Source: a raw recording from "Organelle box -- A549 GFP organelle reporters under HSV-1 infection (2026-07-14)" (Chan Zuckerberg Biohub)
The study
Live A549 human lung adenocarcinoma cells, each well carrying one GFP-tagged organelle marker, are left uninfected or given mCherry-tagged herpes simplex virus 1 (HSV-1) at MOI 3 and imaged every 3 h by spinning-disk confocal.

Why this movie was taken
It is one field of many in a collection following organelle markers with and without infection; nobody chose it for what it shows. This is well D3, virus added. Top left: GFP reporter, labelled ATG101 (autophagosome formation sites) by the archive; this name is doubtful, since the pattern matches EDC4 (P-bodies) on other plates and two lines may have been swapped. Top right: label-free phase, one plane. Bottom left: viral mCherry, which fills infected cells, one plane. Bottom right: Hoechst (DNA), one plane. There are 6 frames, at 0, 3, 6, 9, 12 and 15 h after virus addition; 0.351 µm per pixel. GFP is a maximum projection that may not span the cells' whole depth. Fluorescence is reduced in size, shown at gamma 0.7 with fixed contrast, and may saturate. Bleaching, drift and focus are uncorrected; cells can move, divide or detach unseen between frames. Uninfected control movies share the layout.

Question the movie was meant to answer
Do the GFP pattern, cell shape, nuclear DNA stain and viral mCherry signal change over 15 h after virus addition, and if so in which cells and when?

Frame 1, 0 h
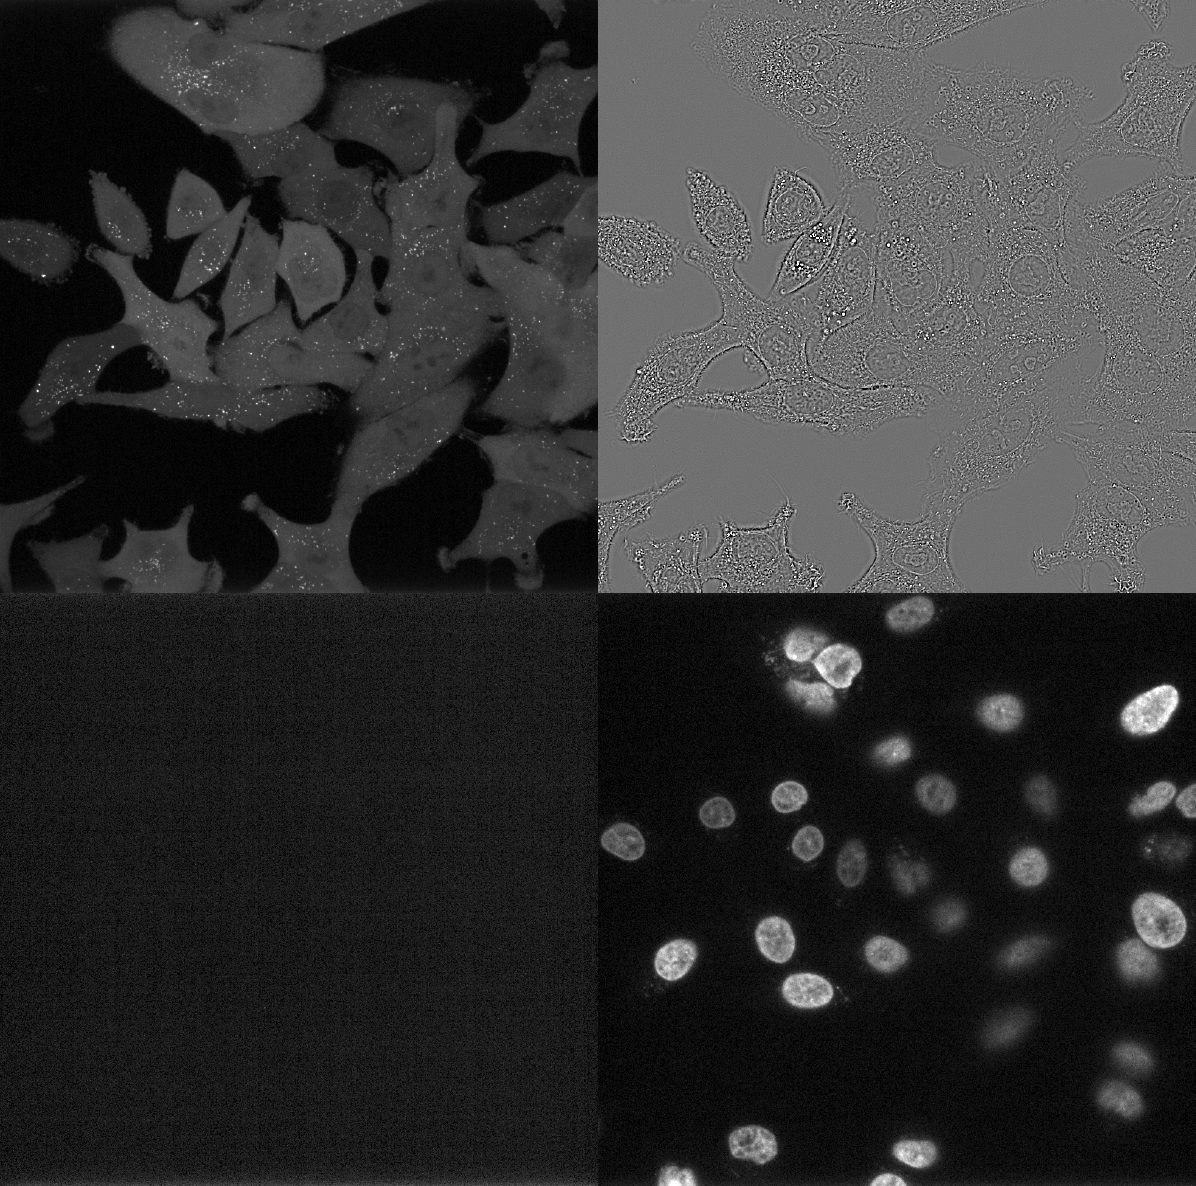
These A549 cells are a lung epithelial tumour line, and at 0 h they look like an uninfected culture. Most are spread and attached in a patchy sheet with open gaps, while a few neighbours are compact and spindle-shaped. Their nuclei are mostly smooth ovals with textured interphase chromatin. One very large cell region holds three touching nuclei, so it is either multinucleate or several overlapping cells. Dimmer, blurred nuclei probably lie outside the single Hoechst plane.

The GFP reporter sits in a diffuse cytoplasmic pool plus small puncta, whose number varies from cell to cell. If it is ATG101, a subunit of the ULK1 complex, puncta would mark sites where autophagosomes begin; if it is EDC4, they would be P-bodies, condensates of mRNA-decapping factors. This frame cannot decide between them.

HSV-1 is known to deliver its genome to the nucleus, express genes in a cascade and replicate DNA there, while its proteins degrade mRNA and restrain autophagy. Either puncta type could therefore respond. At MOI 3, about 95% of cells should receive virus if it is distributed randomly. No cell yet shows mCherry above background, as expected before viral gene expression, so this frame is each cell's own baseline.

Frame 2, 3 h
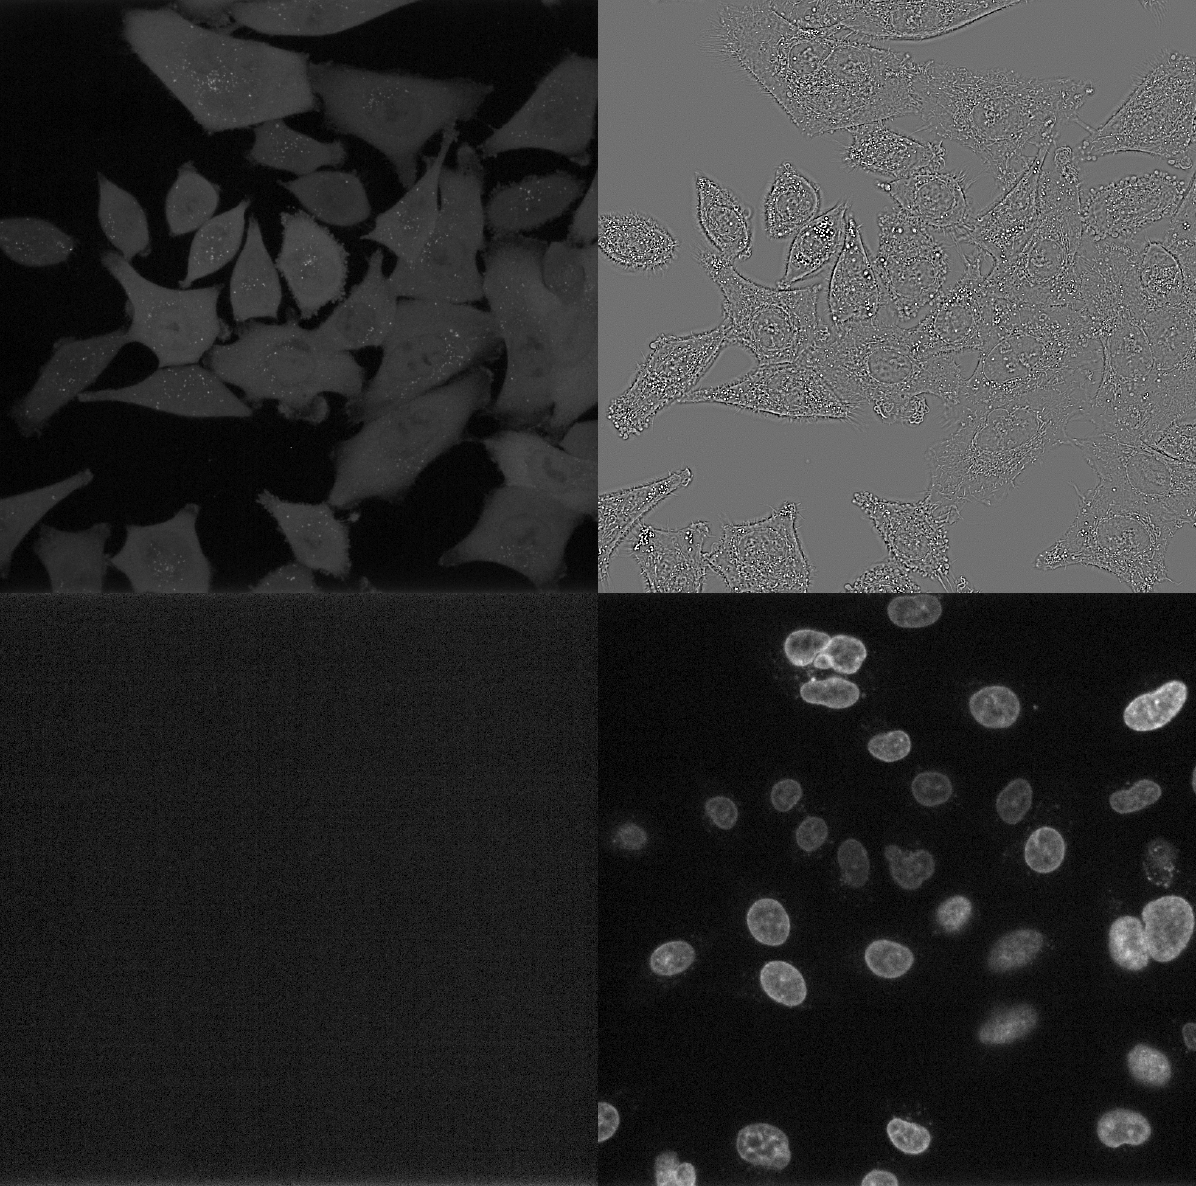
The cells show no sign of viral gene expression yet, as mCherry stays at background in all of them. This does not show that they are uninfected, because HSV-1 entry and its first gene expression can precede a detectable reporter signal.

The cells have nevertheless rearranged. Several in the upper centre have drawn in their margins and parted from neighbours, and a cell at the lower edge has separated from the one above. Cells of two uninfected wells spread over more of the dish in the same 3 h, whereas here the covered area slips from about 58% to 55%. An early response to the virus inoculum is therefore possible, though ordinary motility or well-to-well differences could explain so small a change.

GFP puncta are fewer or fainter in most cells, including the large cell's perinuclear cluster, and their density falls by about half. The diffuse pool dims too, so the puncta have not simply dissolved into it. Uninfected cells lose a similar share of puncta over these hours, so the loss needs no virus; recovery from handling, bleaching or focus are likelier causes.

Nuclei keep textured interphase chromatin, and their sharper rims probably reflect focus. The large cell's three nuclei remain together within one outline, favouring a multinucleate cell.

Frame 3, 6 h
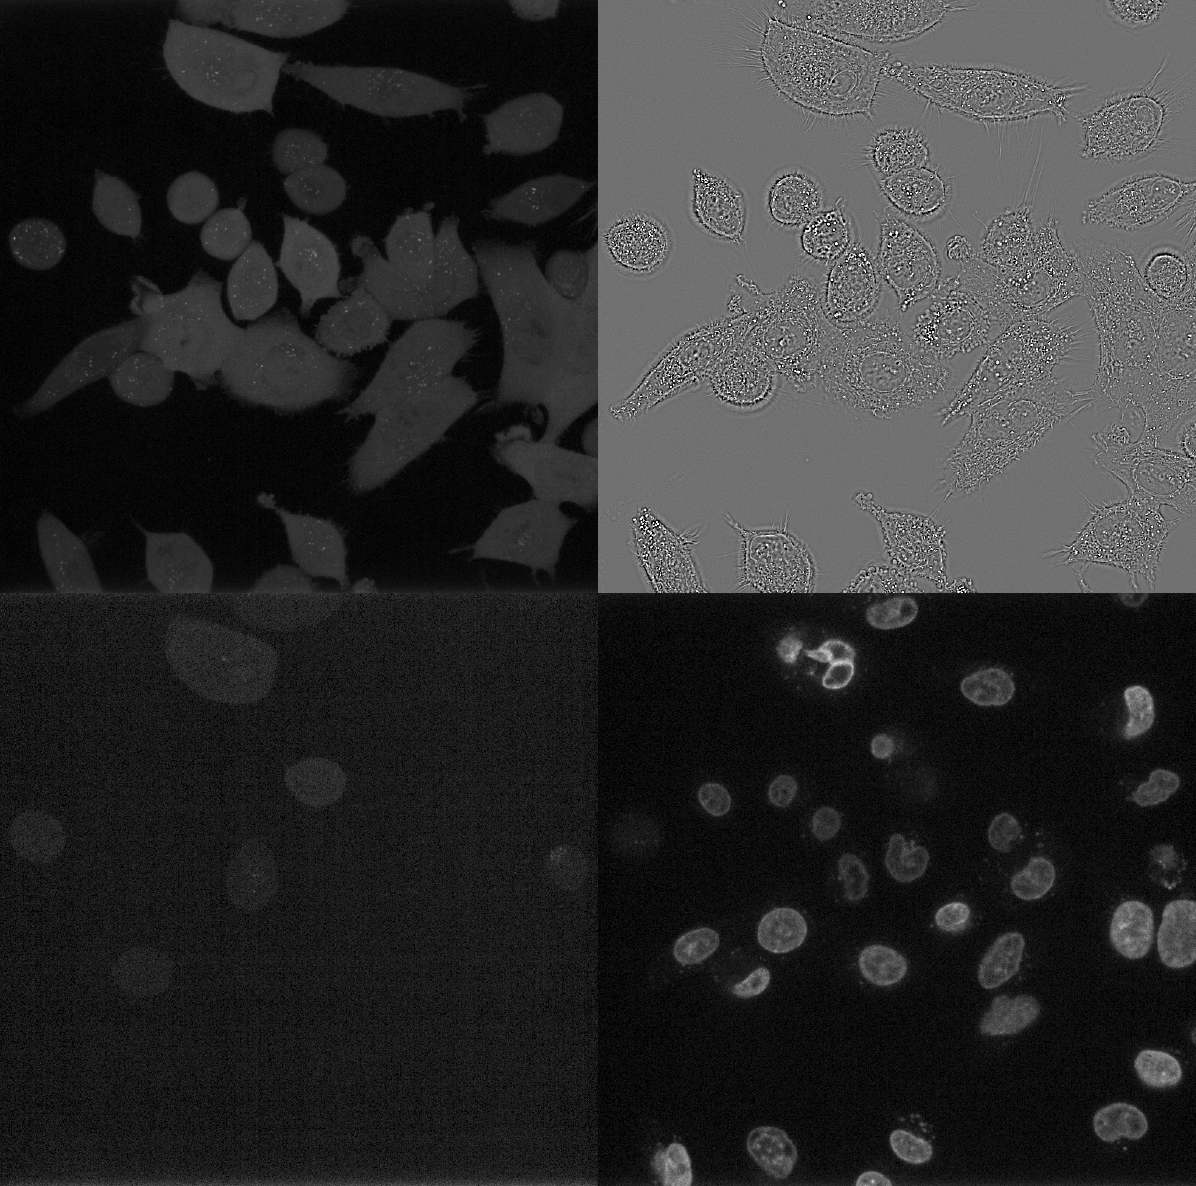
Viral gene expression has become detectable: faint mCherry now fills about seven cells, including the large multinucleate cell, its neighbour at the top edge and several rounded cells. A few faint specks already stand out in the multinucleate cell, in an oval cell of the central cluster and in a rounded cell at the field's edge. The rest may be uninfected or still below detection.

The clearest nuclear change is in the multinucleate cell. Its nuclei have shrunk and reshaped, two to about half their 3 h area in this plane, and these now show a bright DNA rim around a dark interior. The top neighbour's nucleus has a dark hole, and a rounded positive cell's nucleus has become a crescent. In other HSV-1 infections, viral replication compartments push host chromatin to the nuclear edge (PMC6832731), which probably explains the hollowing. The shrinkage comes as the cell itself contracts, so a less flattened nucleus may contribute; apoptosis or optical sectioning could mimic parts of it.

Cells also round and retract widely, leaving fine fibres as adhesions give way, and the area they cover drops from about 55% to 39%. Cells in uninfected wells keep spreading over these hours, so the retraction goes with virus exposure rather than with imaging alone. Some mCherry-negative cells retract too, so rounding probably precedes the reporter in them, or reflects a response to the inoculum or to neighbours. GFP puncta thin further in the multinucleate cell but persist in a rounded positive cell, so expression and puncta loss are not yet tightly linked.

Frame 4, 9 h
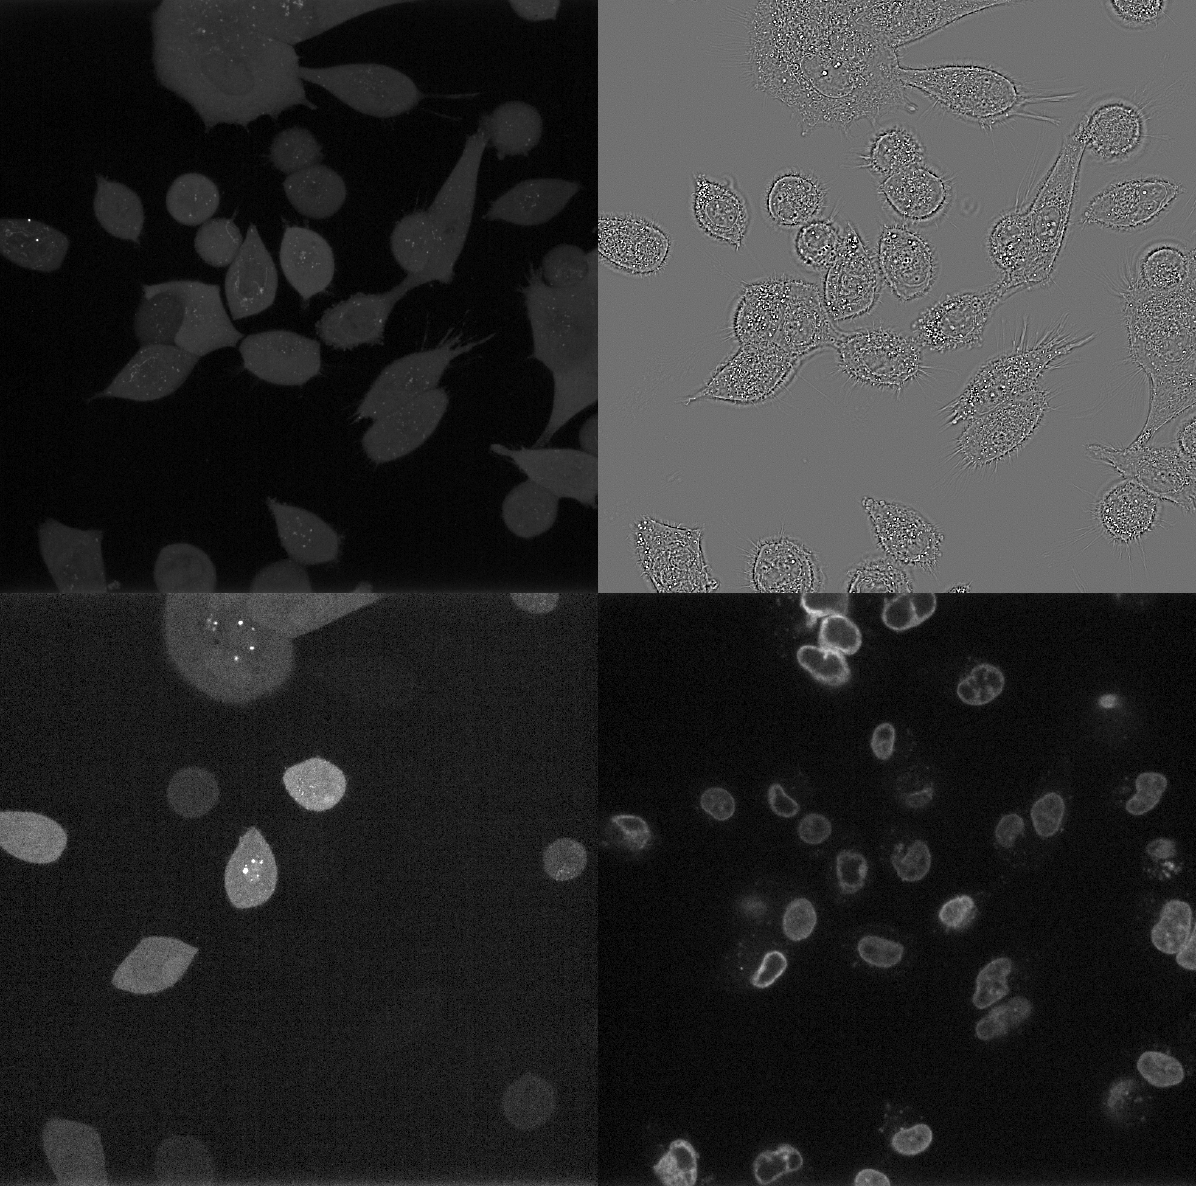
Viral gene expression now accelerates. The teardrop-shaped cell and others faintly positive at 6 h fill strongly with mCherry, while several previously negative cells become weakly positive, so cells are switching on asynchronously. In the teardrop and multinucleate cells, mCherry also gathers into bright foci over or beside nuclei; viral protein assemblies or vesicles could produce these.

Nuclear remodelling broadly accompanies expression: chromatin rims now surround dark interiors in most clearly positive cells and in two newly, weakly positive ones. The multinucleate cell's lower neighbour, barely above background in mCherry, already has patchy, partly cleared chromatin. The multinucleate cell's nuclei re-expand, one to about its 3 h area, while keeping their rims. Lasting rims without continued shrinkage argue against apoptosis, but the cell respreads at the same time, so flattening could restore nuclear area without any growth of replication compartments, and no compartment is labelled.

Contraction is partly reversible: the multinucleate cell respreads and overlaps, or possibly fuses with, its neighbour. Several mCherry-negative cells still contract; one with dim GFP, elongated at 6 h, has probably rounded up, leaving a dim disc with a blurred nucleus against a flatter, brighter neighbour. Infection below detection remains possible. GFP puncta persist in the teardrop and multinucleate cells but are sparse in other positives, giving no uniform reporter response.

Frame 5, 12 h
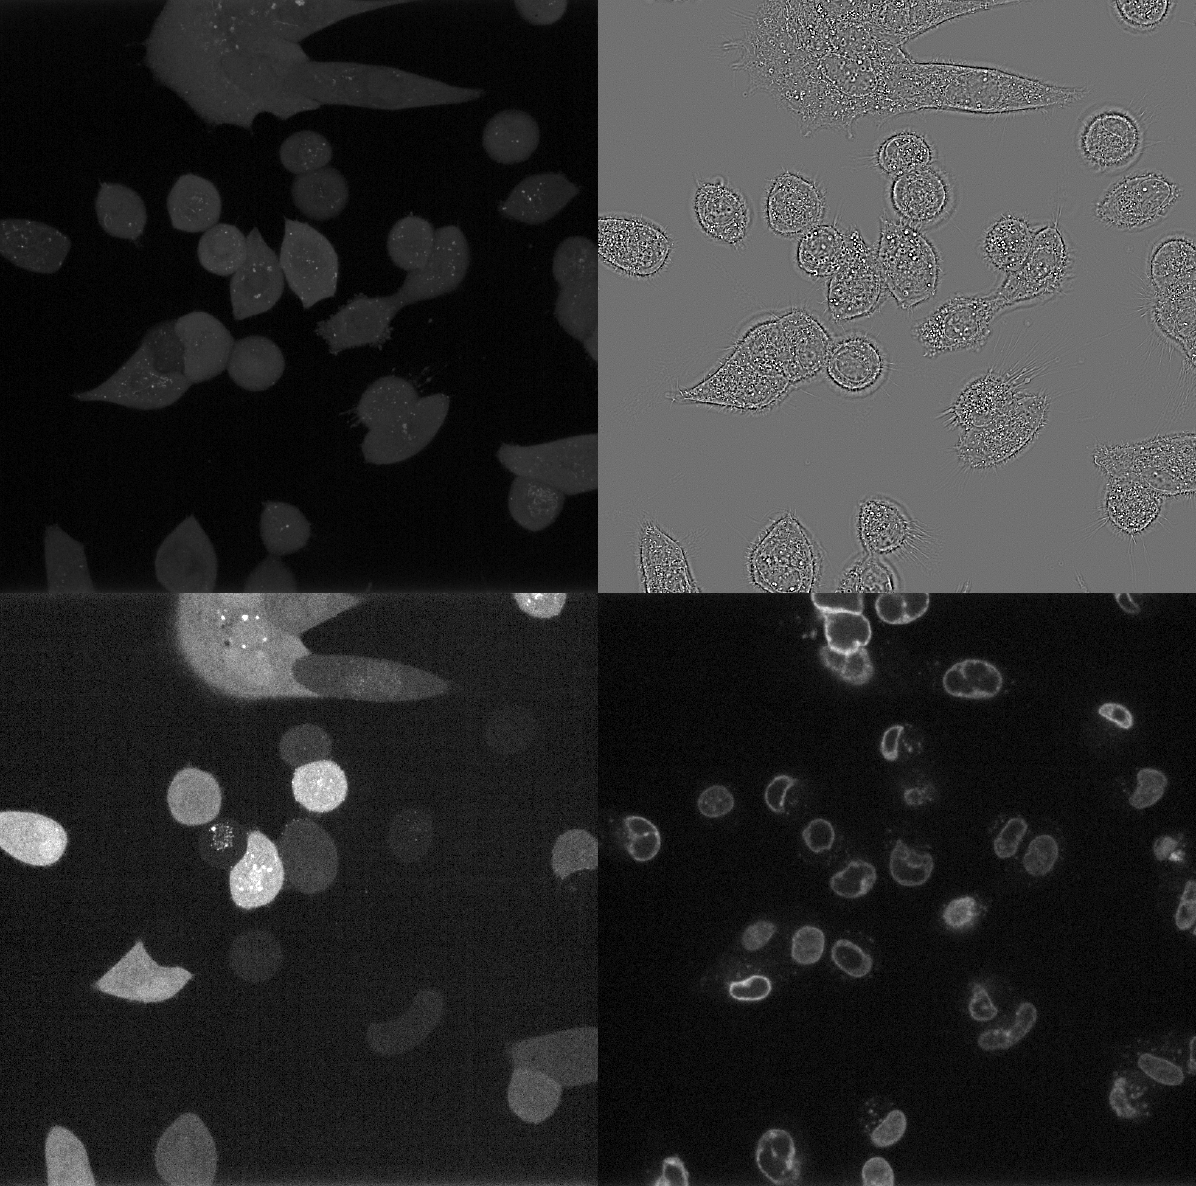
Infection now spreads through more of the field as existing positives intensify. The teardrop cell, the multinucleate cell and other early positives accumulate more mCherry, while several negative cells become faintly positive, consistent with staggered gene expression. Secondary spread is possible but cannot be shown.

The multinucleate cell's lower neighbour lengthens and abuts it, yet a sharp mCherry step separates them, arguing against free mixing of their cytoplasm. Its nucleus, patchy at 9 h with almost no mCherry, becomes a bright-rimmed shell about a quarter larger in section. Chromatin remodelling can therefore be under way before the reporter signal is strong. Expanding replication compartments remain the likely cause of the hollowing.

A small round cell beside the teardrop cell shows mCherry foci over its rimmed nucleus despite weak diffuse signal, so foci do not require heavy accumulation; nuclear viral assemblies are one possibility.

The rounded, GFP-dim cell seen at 9 h, with its own blurred nucleus and almost no mCherry, now indents a strongly positive neighbour that becomes concave around it. Several newly positive cells round up as adhesions retract. GFP puncta thin in the lengthened neighbour but become conspicuous in a rounded positive cell near the lower right, so the reporter response stays cell-specific.

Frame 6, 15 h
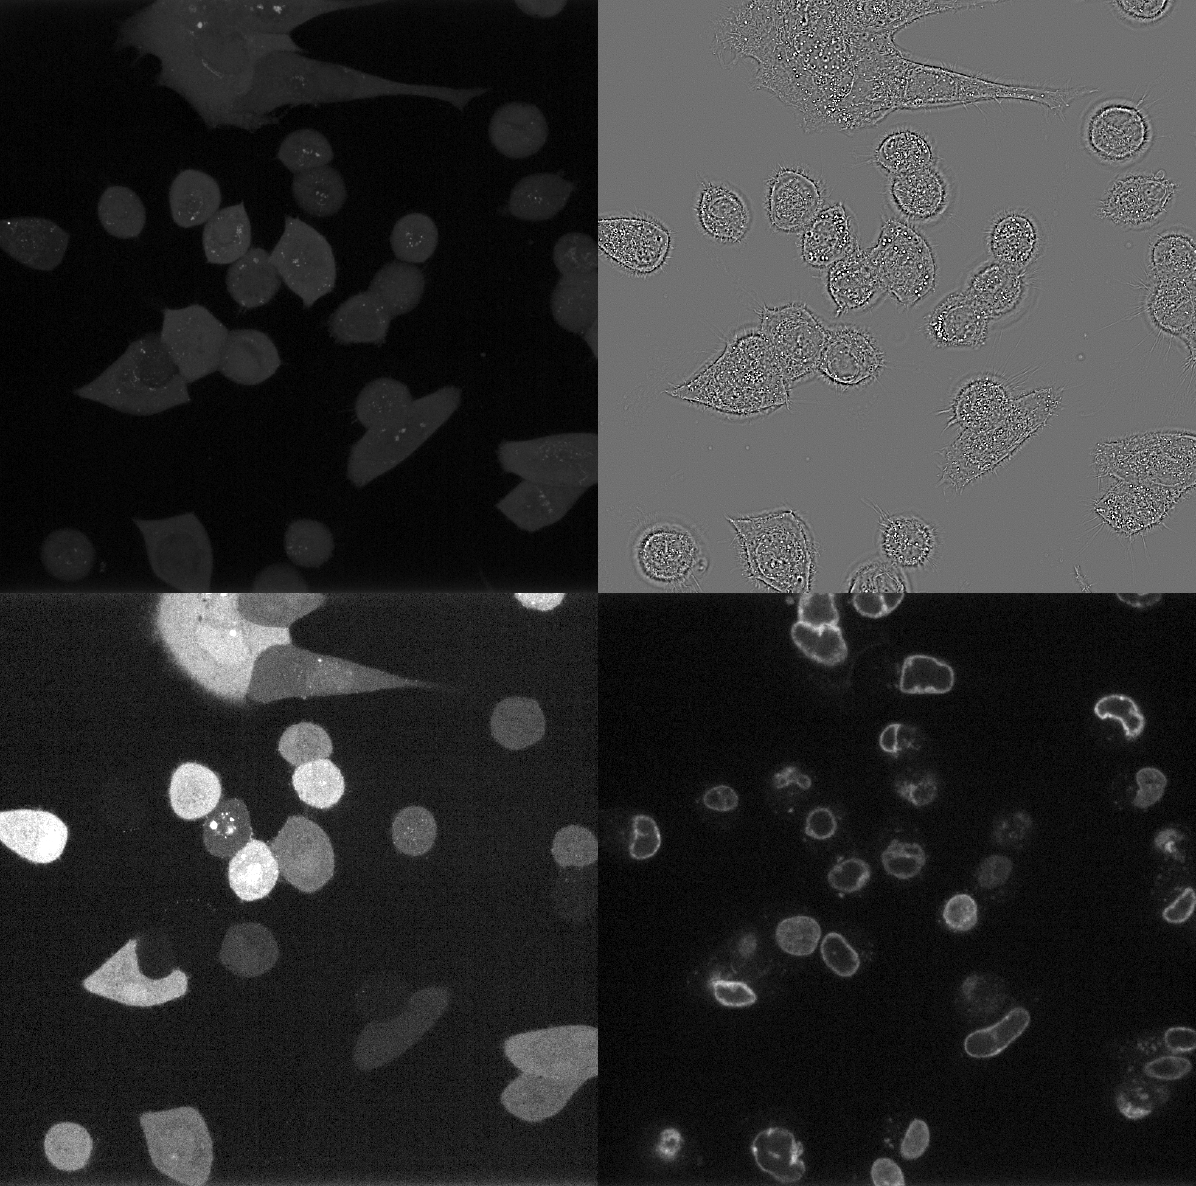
About two-thirds of the visible cells now express clear viral mCherry, and no cell visibly bursts. Early positives gain mCherry, and two faintly positive round cells right of the central cluster brighten clearly. The upper one's small nucleus becomes a larger, bent, thick-rimmed shell while the cell stays round. Expanding replication compartments that push chromatin outward fit this, but its section is still smaller than at 3 h, and a shift of the nucleus through the single plane could add to the change.

As the teardrop cell rounds, its mCherry concentrates centrally, probably over the nucleus. In its small neighbour, many fine foci give way to fewer, larger ones, suggesting that viral assemblies merge or grow, though one plane cannot establish fusion. The multinucleate cell loses most foci from this plane while its nuclear region stays brighter; the sharp mCherry step with its neighbour persists.

Some mCherry-negative cells still round up, while one beside the triangular positive cell respreads around a smooth oval nucleus, so rounding is not irreversible. That nucleus widens by about three-quarters with no mCherry and no rim, which shows that nuclear area follows cell spreading; the rim is the better sign of infection.

GFP puncta become clearer in several rounded strong positives, arguing against simple infection-driven loss, although rounding may stack puncta in projection. The diffuse GFP level is similar in positive and negative cells. The marker's identity remains unresolved.

